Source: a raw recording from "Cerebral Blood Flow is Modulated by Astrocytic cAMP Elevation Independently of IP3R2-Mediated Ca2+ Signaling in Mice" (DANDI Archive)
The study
Astrocytes wrap brain blood vessels. The authors ask whether raising cAMP in mouse cortical astrocytes changes vessel diameter, and whether this needs calcium release through IP3R2. bPAC, a bacterial enzyme that makes cAMP under blue light, is expressed in astrocytes by AAV.

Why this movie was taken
It is one of a set of recordings in IP3R2 wild-type and knockout mice given light pulses. This one is a wild-type male, 15 weeks, awake; somatosensory cortex is seen from above with a one-photon macroscope. Albumin-mScarlet labels plasma, so surface vessels are bright; astrocytes and cAMP are not shown. Left: fluorescence. Right: smoothed change from the first 14 s, from -5% (black) to +5% (white), mid-grey none. Bright lines along both walls mean widening, dark lines narrowing, one of each movement. The clip runs 0 to 89.4 s, 150 frames 0.6 s apart, each averaging 3 raw frames, excerpted from a longer recording. Blue light: 14.2 to 15.2 s; its camera leak can dim all vessels. Small sideways shifts were corrected and broad brightness changes divided out; residual bleaching may slowly brighten vessels evenly. Scale not recorded; view may be rotated or mirrored.

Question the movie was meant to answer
Do surface vessels change in diameter or brightness around the light pulse, and if so which, when and in what direction?

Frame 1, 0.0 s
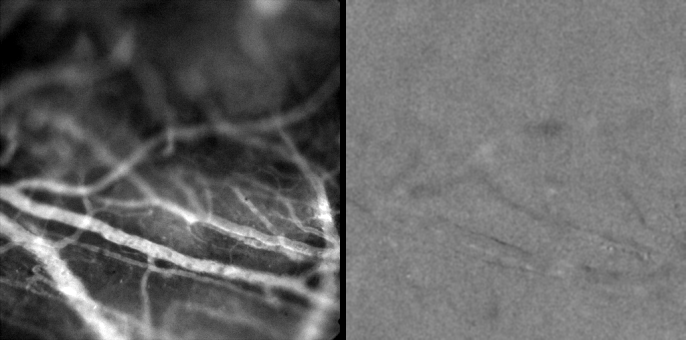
The vessels on the surface of this awake mouse's cortex are in their resting state, before any blue light. Albumin-mScarlet fills the plasma, so the lumens shine: broad trunks converge at the edges of the field and take in finer branches, with tiny vessels between them. Arteries and veins are not labelled separately. Arterial smooth muscle sets diameter by contracting or relaxing, while veins have little muscle and change mostly passively and slowly. Astrocytes, unseen here, wrap penetrating vessels and capillaries with endfeet and form the glia limitans beneath the pial vessels, so any signal they send probably reaches surface arteries by diffusion or by conduction along the wall.

The one-second pulse should make bPAC raise cAMP inside the astrocytes. The question is whether vessel diameter follows, and whether that needs IP3R2 calcium release, which is intact in this wild-type animal.

Tone is close to its baseline average: the long central trunk is within about 1% of its mean width. Faint dark lines run along the trunk and its thin neighbour, and along the oblique vessel above, but they are too weak to show smaller calibre, and slight residual tissue movement could explain them.

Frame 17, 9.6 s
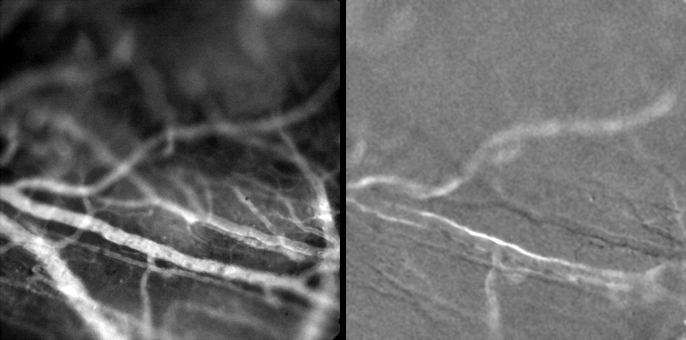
The vessels are changing calibre on their own: no blue light has been delivered yet, so bPAC cannot be the cause. The long central trunk, the winding vessel above it that meets it at the edge of the field, and the small branch below the trunk behave as one set. They were narrower than their mean at 3.0 s and again at 6.6 to 7.8 s, close to it in between, then widened together within about 2 s, now showing bright walls or lumens. Such joint, fast reversal suggests a connected arterial tree whose smooth muscle relaxes together, probably through vasomotion or an arousal-linked dilation, though small movement may add to it, since the trunk brightens mostly along one wall at a time.

The oblique vessel between them does not follow. It brightened briefly at 1.8 and 6.6 s and is now slightly dark, so it may be a vein with varying plasma content. A light response must therefore exceed or outlast these swings.

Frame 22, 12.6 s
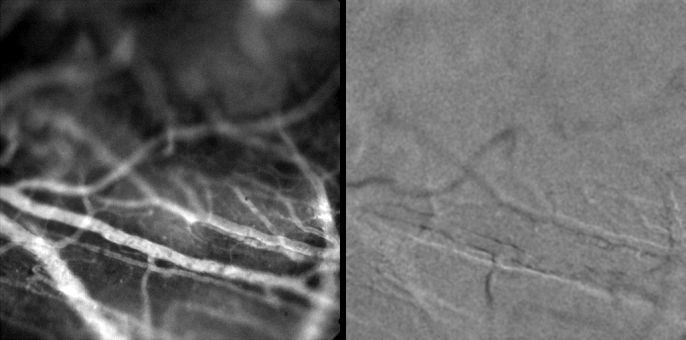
The suspected arteries complete a spontaneous dilation and return to baseline before the light pulse. At 10.2 s the winding vessel and small branch brighten further, and the central trunk brightens along both walls, which supports real widening over pure displacement. Most of this is gone by 10.8 s. A slight rebound follows in the trunk and branch at 12.0 s, and by 12.6 s the branch and part of the winding vessel are a little narrower than their mean.

Smooth muscle regaining tone could explain the return, but losing most of it within one 0.6 s step is fast for muscle contraction alone. Passive stretch by blood pressure, with heartbeat or breathing sampled too slowly, may contribute.

The oblique vessel shows paired bright and dark edges at 10.8 to 11.4 s and again now, as does the trunk now, indicating tissue shift. This weakens my earlier suggestion of changing plasma content there.

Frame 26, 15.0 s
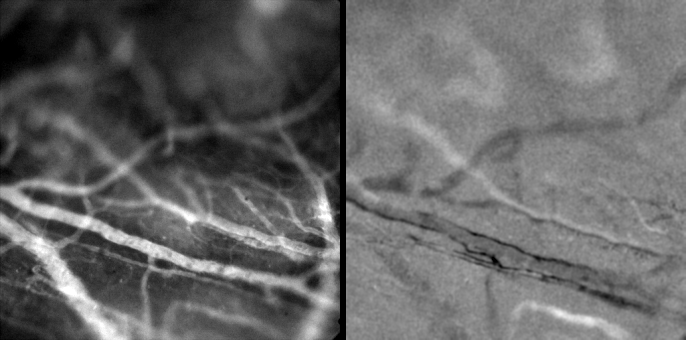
The suspected arterial tree appears to narrow as the blue light comes on, but by no more than it did on its own earlier. The trunk and winding vessel had settled almost to their mean by 13.8 s. At 14.4 s the trunk darkens along both walls, as do its thin neighbour and the winding vessel, and this holds at 15.0 s. The trunk's width is about 3% below its mean, within the range of the spontaneous narrowings at 3.0 and 7.8 s, which reached 3 to 4%.

The darkening looks stronger than those partly because light leaking into the camera dilutes the contrast of the vessels, by nearly 3% at 14.4 s and less at 15.0 s. Constriction of arterial smooth muscle would fit the rest, but under a second is very early for bPAC to build up cAMP and for astrocytes to signal to the wall. A startle with tissue movement or focus change is also plausible in an awake animal.

The oblique vessel reverses from dark to bright by 15.0 s, across its width upstream of one-sided edges farther along, and a faint looping vessel below the trunk also brightens, so leak cannot explain everything. Only persistence after 15.2 s would support true constriction.

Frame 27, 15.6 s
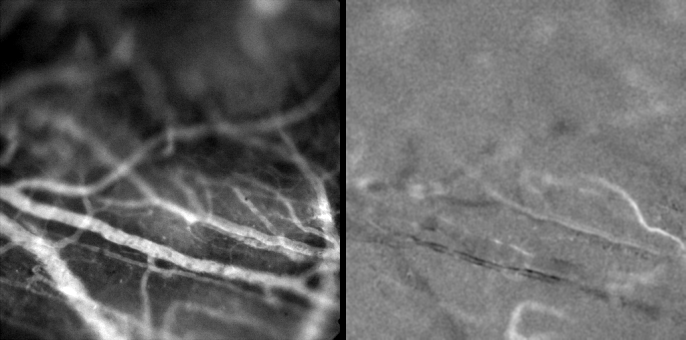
The apparent constriction is undone within 0.6 s of the light going off, so it was not the start of a sustained arterial response to cAMP. The trunk's measured width passes from about 3% below its mean to about 1% above it, the winding vessel is back near its mean, and the dark line along the trunk's upper wall is gone, with a few bright stretches there instead. Light leak ending with the pulse explains part of this; a brief movement, a startle or the start of a spontaneous widening could explain the rest. The oblique vessel's brightening also fades, leaving mainly an edge. Darkness persists only along the trunk's lower side and its thin neighbour, which, with the trunk no longer narrow, probably reflects tissue shift.

A fine branch running toward the vessels at the edge of the field now brightens along its length, and the looping vessel's bright stretch has moved along it. In such small vessels, a passing plasma-rich stretch with fewer red cells could raise the albumin signal without any widening. Neither is yet evidence of a bPAC effect.

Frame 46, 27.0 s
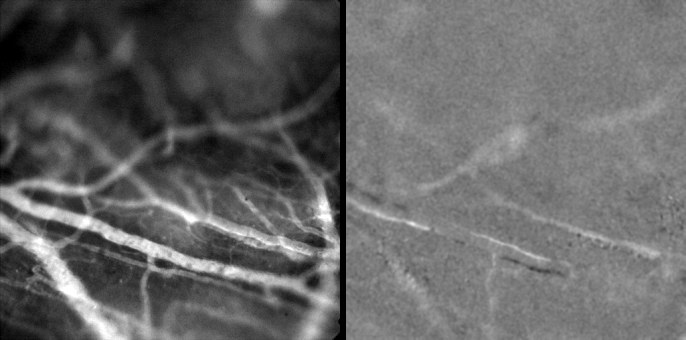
The suspected arterial tree widens briefly right after the pulse, then settles into small swings around its resting calibre. From 16.2 to 17.4 s the trunk is about 4 to 5% wider than its mean, with bright lines along parts of both walls, and the winding vessel and small branch brighten together. By 18.6 s this is over. The timing, about 1 s after the light, would suit an evoked dilation, for example a startle: in awake mice, pial arteries reach peak dilation 1.3 to 2 s after a whisker stimulus (PMC7481125). However, this widening is smaller than the spontaneous one at 10.2 s, so it cannot be assigned to the light.

Slight narrowings follow at 19.2 and 25.2 s, each under 2% and weaker than the one during the pulse, and the calibre otherwise stays near its mean. The trunk's paired bright upper and dark lower edges now indicate some tissue shift.

The oblique vessel is dark at 17.4 s and bright across its upstream width at 19.2 s, opposite to the trunk, which partly revives varying plasma content or passive venous filling. A slower cAMP effect remains possible, but none is visible yet.

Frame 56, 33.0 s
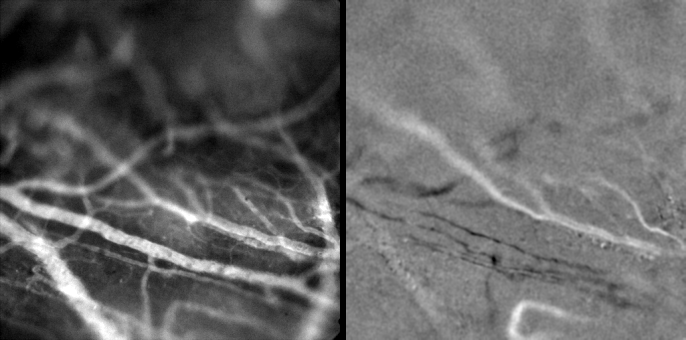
The suspected arteries and the oblique vessel now swing in opposite directions, twice. At 30.0 s the trunk narrows by about 3% along both walls and the winding vessel darkens, while the oblique vessel brightens along most of its length. By 31.2 to 31.8 s the trunk has passed through its mean to about 2% wider. At 33.0 s it is again about 3% narrow, and the oblique vessel is brighter than before, with the looping vessel and the fine branch bright too.

Simple tissue shift would not brighten whole widths, so this strengthens the idea that the oblique vessel is a vein. Within the fixed cranial space, smaller arteries leave room for passive venous filling; a plasma-rich stretch could instead raise the albumin signal in the fine branch and looping vessel. The rapid reversal argues against slow smooth-muscle tone alone and favours brief arousal or a pressure change.

The venous-type brightening is the strongest so far, but the arterial narrowing is no deeper than before the light. It comes about 18 s after the pulse, and only persistence would suggest a delayed cAMP effect.

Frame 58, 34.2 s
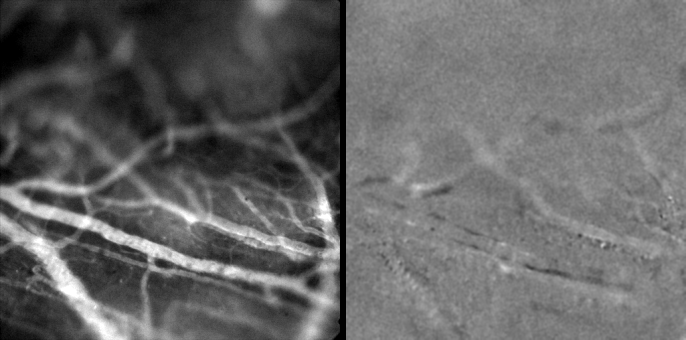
The suspected arteries reach their narrowest at 33.6 s, nearly 4% below mean, and are already recovering by 34.2 s, so this was not the start of a lasting cAMP response. At 33.6 s the trunk keeps its dark upper-wall line, and by 34.2 s only dark fragments remain, mainly along its lower side, with its width about 1.5% below mean. The winding vessel's paired bright and dark edges suggest tissue shift rather than narrowing.

The bright vessels do not fade together. The looping vessel returns to its mean in one step, while the fine branch still shows at 33.6 s. The oblique vessel fades first in its far part, while its part toward the edge where vessels converge grows brighter at 33.6 s and fades later. Such a front, moving along the vessel over about 0.6 s, fits plasma-rich blood washing through, probably toward that edge though flow is not measured, so my emphasis on passive venous filling was too strong. Brief arousal or a pressure change could still drive the arterial part.

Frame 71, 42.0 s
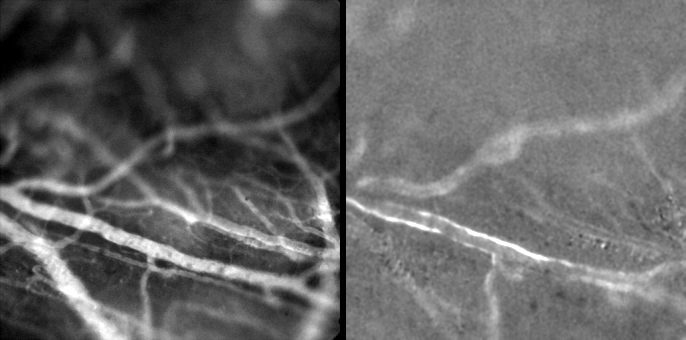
The suspected arterial tree now dilates together, about as strongly as in its spontaneous dilation before the light. The trunk brightens along both walls while its centre stays near its mean, and its width is 7 to 8% above baseline against 6 to 7% at 10.2 s, which indicates real widening rather than tissue shift or more plasma signal. The winding vessel brightens along its whole visible length and the small branch below the trunk joins, while the oblique vessel stays near its mean, supporting its separate, probably venous identity.

An earlier, smaller dilation preceded this one. From 36.0 to 37.2 s the trunk was about 4% wider than its mean, though dark lines along its lower side show that movement was mixed in, and this had faded by 38.4 s. Mild narrowing of the winding vessel and trunk followed until 40.8 s, so the present jump took about 1.2 s.

Such a sudden, tree-wide onset, about 27 s after the light, fits smooth muscle relaxing in an arousal- or movement-linked dilation, as known in awake mice. A delayed cAMP effect is possible, but a similar swing came before the pulse, and only persistence would favour it.

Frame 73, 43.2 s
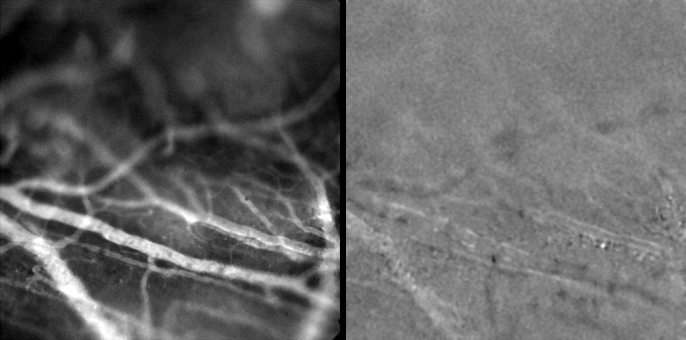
The arterial dilation collapses within 1.2 s, so the widening at 42.0 s was not the start of a lasting cAMP response. The small branch, the winding vessel and the trunk's lower wall lose most of their brightening by 42.6 s, while the trunk's upper wall holds on. By 43.2 s the trunk is back at its mean width with only faint bright lines, and the branch, especially at its origin, and parts of the winding vessel are slightly dark.

The fall is as quick as the rise. Regaining tone often takes seconds, so a blood-pressure surge passing through the tree may contribute, perhaps on top of a brief arousal change. Undersampled heartbeat alone is a weak candidate: each image averages over several beats of a mouse heart, which runs at about 5 to 10 Hz (PMC12361817), and the widening spans several consecutive images. Nothing here measures pressure or muscle tone.

As the arteries shrink, the oblique vessel gains faint bright lines along both edges, and the broad vessel below the trunk's upstream end brightens slightly across its width. Both are probably veins filling passively or carrying more plasma, though the change is small.

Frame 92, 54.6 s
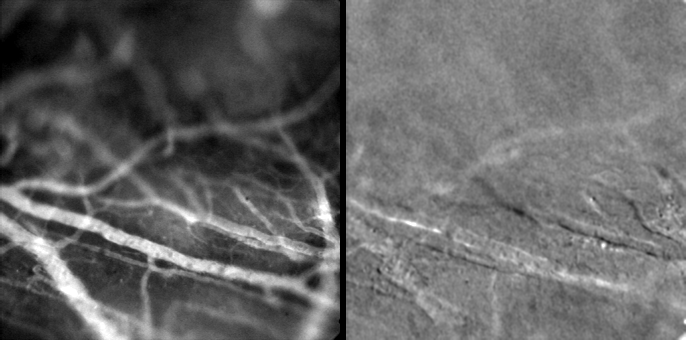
The vessels keep fluctuating without settling at a new calibre. The trunk undershoots by about 3% at 44.4 s, and at 45.6 s the oblique and looping vessels light up strongly while dark lines run along the trunk's lower side and thin neighbour, another handover like that at 33.0 s. At 46.8 s the winding vessel and small branch brighten, as does one stretch of the trunk's upper wall, and this largely fades by 49.2 s. After a further narrowing at 50.4 s the trunk widens by about 3% at 52.8 s, bright along most of its upper wall.

By 54.6 s, about 39 s after the light, the trunk is again about 3% wider and brightens broadly downstream, while the oblique vessel and the fine branch, the latter bright at 51.0 s, are dark. This reverses the 33.0 s pattern, though light and dark lines side by side along the oblique vessel suggest some tissue shift.

The trunk widens and narrows with the winding vessel and its own branch, so its bright single wall is best read as slight widening mixed with displacement. Swings of this size came before the pulse, so they cannot be attributed to cAMP without persistence.

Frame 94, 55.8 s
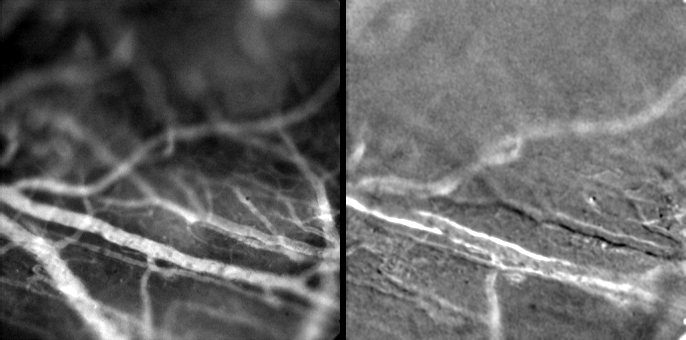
The suspected arterial tree dilates together, about 41 s after the light and more than at any earlier point. The trunk's walls brighten in steps: mainly upper-wall segments at 54.6 s, both walls by 55.2 s, then strongly along most of its length at 55.8 s, when it is about 10% wider than its mean while much of its centre stays near the mean. The small branch brightens over the same steps, and the winding vessel mostly in the last one. Paired walls and joint timing indicate real widening of one arterial tree.

The oblique vessel darkens along its lower side, most strongly at 55.2 s, with a fainter bright line above. That is partly displacement, but slight compression or emptying of a vein as arteries expand could add to it.

Relaxing smooth muscle, perhaps during arousal or movement, fits this stepwise build-up better than a single pressure pulse, and a small shift of the tissue at the same time suggests that the animal moved. A delayed cAMP effect would need the widening to last, unlike at 42.0 s.

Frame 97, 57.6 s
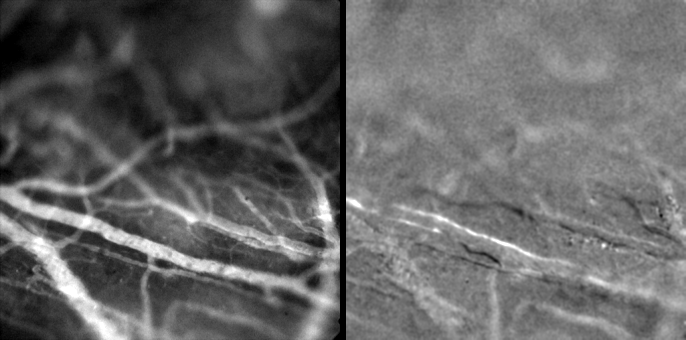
The arterial dilation peaks and then halves, without returning to rest. At 56.4 s the trunk is bright along both walls and about 11% wider than its mean, with the winding vessel and small branch also bright, the widest state so far. By 57.0 s the winding vessel and the trunk's lower wall have faded sharply. By 57.6 s the winding vessel is close to its mean and the branch only faintly bright, but the trunk is still about 5% wide. Its lower wall is dark near the branch's origin and its upper wall still bright, so tissue shift is mixed into this residual widening.

A rise over about 2 s and a partial fall within 1.2 s leave brief arousal, movement or a pressure transient likely. A sustained cAMP effect would require the remaining widening to hold.

The oblique vessel's far part is dimmest at 56.4 s, just as the arteries are widest, so passive emptying of a vein as they expand remains possible; its sharp dark line nearer the edge is already weakening and probably owes more to displacement. As the arteries shrink, the looping vessel and the broad vessel below the trunk brighten slightly, as the latter did after 42.0 s, probably from venous refilling or plasma-rich blood.

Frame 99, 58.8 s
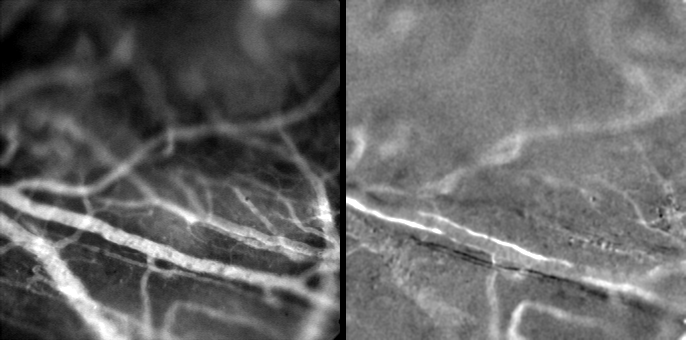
The arterial tree is widening again before it has returned to rest, about 44 s after the light. The trunk, still about 5% wide at 57.6 s, reaches about 7.5% by 58.8 s. Its upper wall brightens strongly and a second bright line runs on the opposite side upstream, while the winding vessel lights up along its length and the branch stays bright. Dark lines along the trunk's lower side farther downstream and along its thin neighbour show that tissue shift is mixed in. A second dilation riding on the first, as in repeated arousal or continued movement, would fit, though behaviour is not recorded here.

Blood content changes alongside. The oblique vessel brightens across its upstream width, with a side branch, at 58.2 s, while the winding vessel is near its mean, and is back near its mean by 58.8 s as the arteries widen. The looping vessel's bright stretch moves along it over both steps, and the fine branch lights up at 58.8 s. Such staggered filling fits plasma-rich stretches, with fewer red cells, passing through these small vessels.

The widening has now lasted about 3 s, no longer than a brief arousal could explain, so a distinct cAMP effect is not shown.

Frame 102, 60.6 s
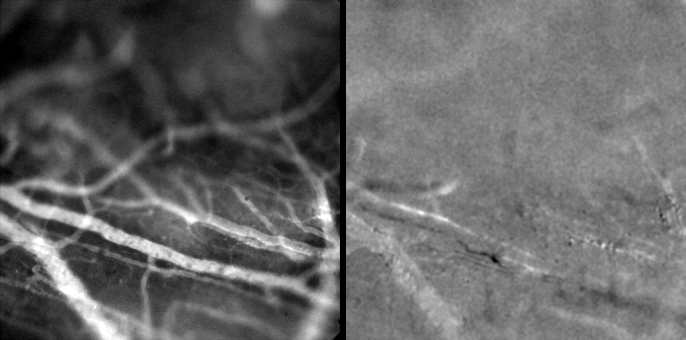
The suspected arterial tree reaches a second peak and then returns close to its resting calibre by 60.6 s, some 45 s after the light, so this double dilation ends without a lasting cAMP response. At 59.4 s the trunk is about 10% wider than its mean: it loses the dark line along its lower side and brightens strongly along its upper wall, with a second bright line opposite. The winding vessel brightens along its length, outlining both walls at its bend, and the small branch lights up. From 55.8 to 60.0 s the trunk stayed at least 5% wide, the longest widening so far.

The decline takes about 1.2 s and is uneven: the branch and winding vessel fade first, the trunk's upper wall last. A dark spot remains at the branch's origin, perhaps slight local narrowing or displacement. An arousal or movement bout of several seconds with a pressure change would fit.

The looping vessel loses its signal before the dilation peaks, so its brightening probably was passing plasma-rich blood, while the broad vessel below stays faintly bright, as a slowly refilling vein might.

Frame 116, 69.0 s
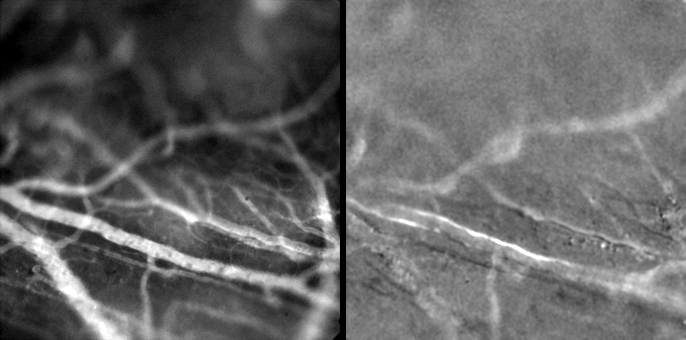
The suspected arterial tree goes through another full swing, narrowing and then widening, about 54 s after the light. At 63.6 to 64.8 s the trunk is dark along both walls and its small branch slightly dark, while the oblique vessel brightens across its width, most clearly upstream at 66.0 s, as the looping vessel lights up. By 67.8 s the oblique vessel has a dark edge and the trunk's upper wall is brightening. By 69.0 s the trunk is strongly bright along that wall, with a second line upstream and broad brightening downstream, and the winding vessel and branch brighten along their lengths.

The joint widening repeats the opposing pattern of 33.0 s, probably vasomotion or arousal. Darkness along the trunk's lower side and thin neighbour shows that tissue shift contributes. The fine branch's brief brightening at 61.8 s, before the trunk's narrowing was clear, fits plasma-rich blood passing through. A lasting cAMP effect would require this dilation to persist, unlike its predecessors.

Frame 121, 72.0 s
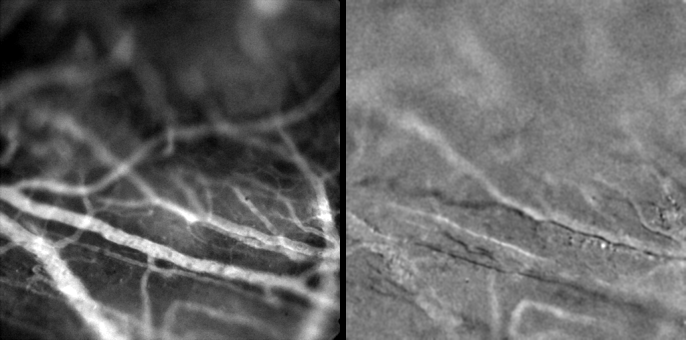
The suspected arterial tree reaches its widest at 69.6 s and then returns to near baseline by 71.4 s, so this dilation, about 54 s after the light, also fails to become a lasting cAMP response. At the peak the winding vessel and small branch are bright along their lengths, and the trunk's paired bright walls upstream support real widening. The winding vessel then fades over about 1.8 s, slower than some earlier collapses, so returning smooth-muscle tone after a brief arousal change is somewhat more plausible here. The trunk ends with a weak bright upper line and dark lower lines, implying tissue shift.

The oblique vessel, partly dark-edged at 70.2 s, brightens across its upstream width from 71.4 s, and the looping vessel follows at 72.0 s. This repeated opposition fits venous refilling or arriving plasma-rich blood. A thin tributary darkens toward its junction with the oblique vessel, whose lower edge is dark beyond; redder blood streaming alongside could explain that, though shift may contribute.

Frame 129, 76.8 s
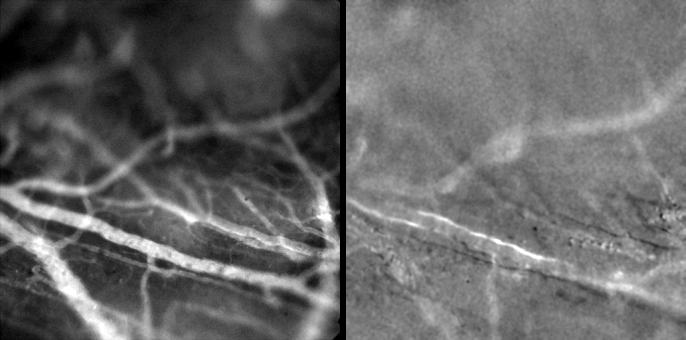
The suspected arterial tree runs through another swing, narrowing and then widening about 62 s after the light, with no settled cAMP response. At 75.0 s the winding vessel darkens near the edge where vessels converge, and the trunk's lower side and thin neighbour are dark. By 76.2 s they are nearer their mean. At 76.8 s the winding vessel brightens along its length, most broadly at its bend, the small branch joins, and the trunk's upper wall brightens strongly. The trunk's lower edge stays dark, so displacement contributes, and the widening is clearest in the winding vessel.

The oblique vessel peaks with the fine branch at 72.6 s, fades, brightens again at 75.0 s, then loses this with slight edge darkening. The looping vessel vanishes at 72.6 s and returns at 74.4 to 75.0 s. Its repeated return as the arteries narrow makes random plasma-rich stretches, which I favoured at 60.6 s, less likely than filling linked to the arterial cycle or slight focus changes.

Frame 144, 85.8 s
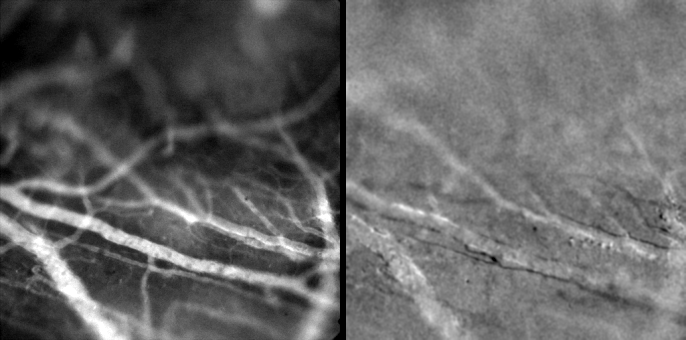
The suspected arterial tree dilates twice and relaxes each time, so about 70 s after the light no lasting cAMP response has appeared. By 78.6 s the trunk is about 10% wider than its mean, with bright lines along both upstream walls, and the winding vessel, outlined at its bend, and the small branch are bright too, which supports real widening. This fades from 79.2 to 82.2 s, then a nearly equal dilation of about 10% peaks at 84.6 s and is gone by 85.8 s. Peaks 6 s apart fit vasomotion or repeated arousal; dark lines along the lower side and thin neighbour show tissue shift too.

The oblique vessel brightens most as the arteries relax, near 81.0 s, consistent with venous refilling or more plasma. It is also bright at 84.6 s with the arteries wide, so it no longer simply opposes them; an even, slow brightening of vessels from background bleaching may add to this.

The looping vessel flickers on while each dilation is still building, at 78.0 and 84.0 s, but is dim at both peaks and brightest at 81.0 s as the arteries narrow. This partly supports a link to the arterial cycle, though focus changes and passing plasma remain possible.

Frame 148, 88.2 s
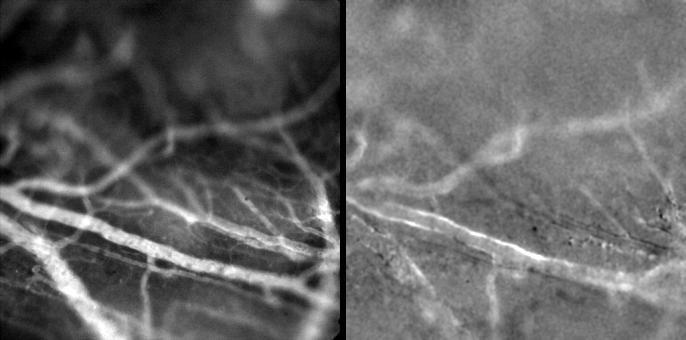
The suspected arterial tree narrows and then dilates within about 2 s, some 73 s after the light, so vessel calibre is still swinging rather than holding a cAMP-driven state. At 86.4 to 87.0 s the trunk is about 2% below its mean and dark along both walls, with its thin neighbour dark and the small branch slightly so, while the oblique vessel is bright. By 87.6 s the trunk is near its mean and the winding vessel and branch begin to brighten. By 88.2 s both walls of the upstream trunk are bright, its width is about 5% above the mean, roughly half the previous two dilations, and the winding vessel and branch stand out along their lengths. Paired walls support real widening, though a dark lower edge midway along the trunk suggests some shift.

The joint reversal fits arousal or pressure-linked vasomotion. As the arteries widen, the oblique vessel loses its brightness, consistent with venous emptying or less plasma.

The looping vessel lights up at 87.0 s during narrowing and is dim at the dilation's peak, as at the two previous peaks, so an inverse link to the arterial cycle gains support, though a loose one. A small or slow bPAC effect cannot be excluded beneath these swings.

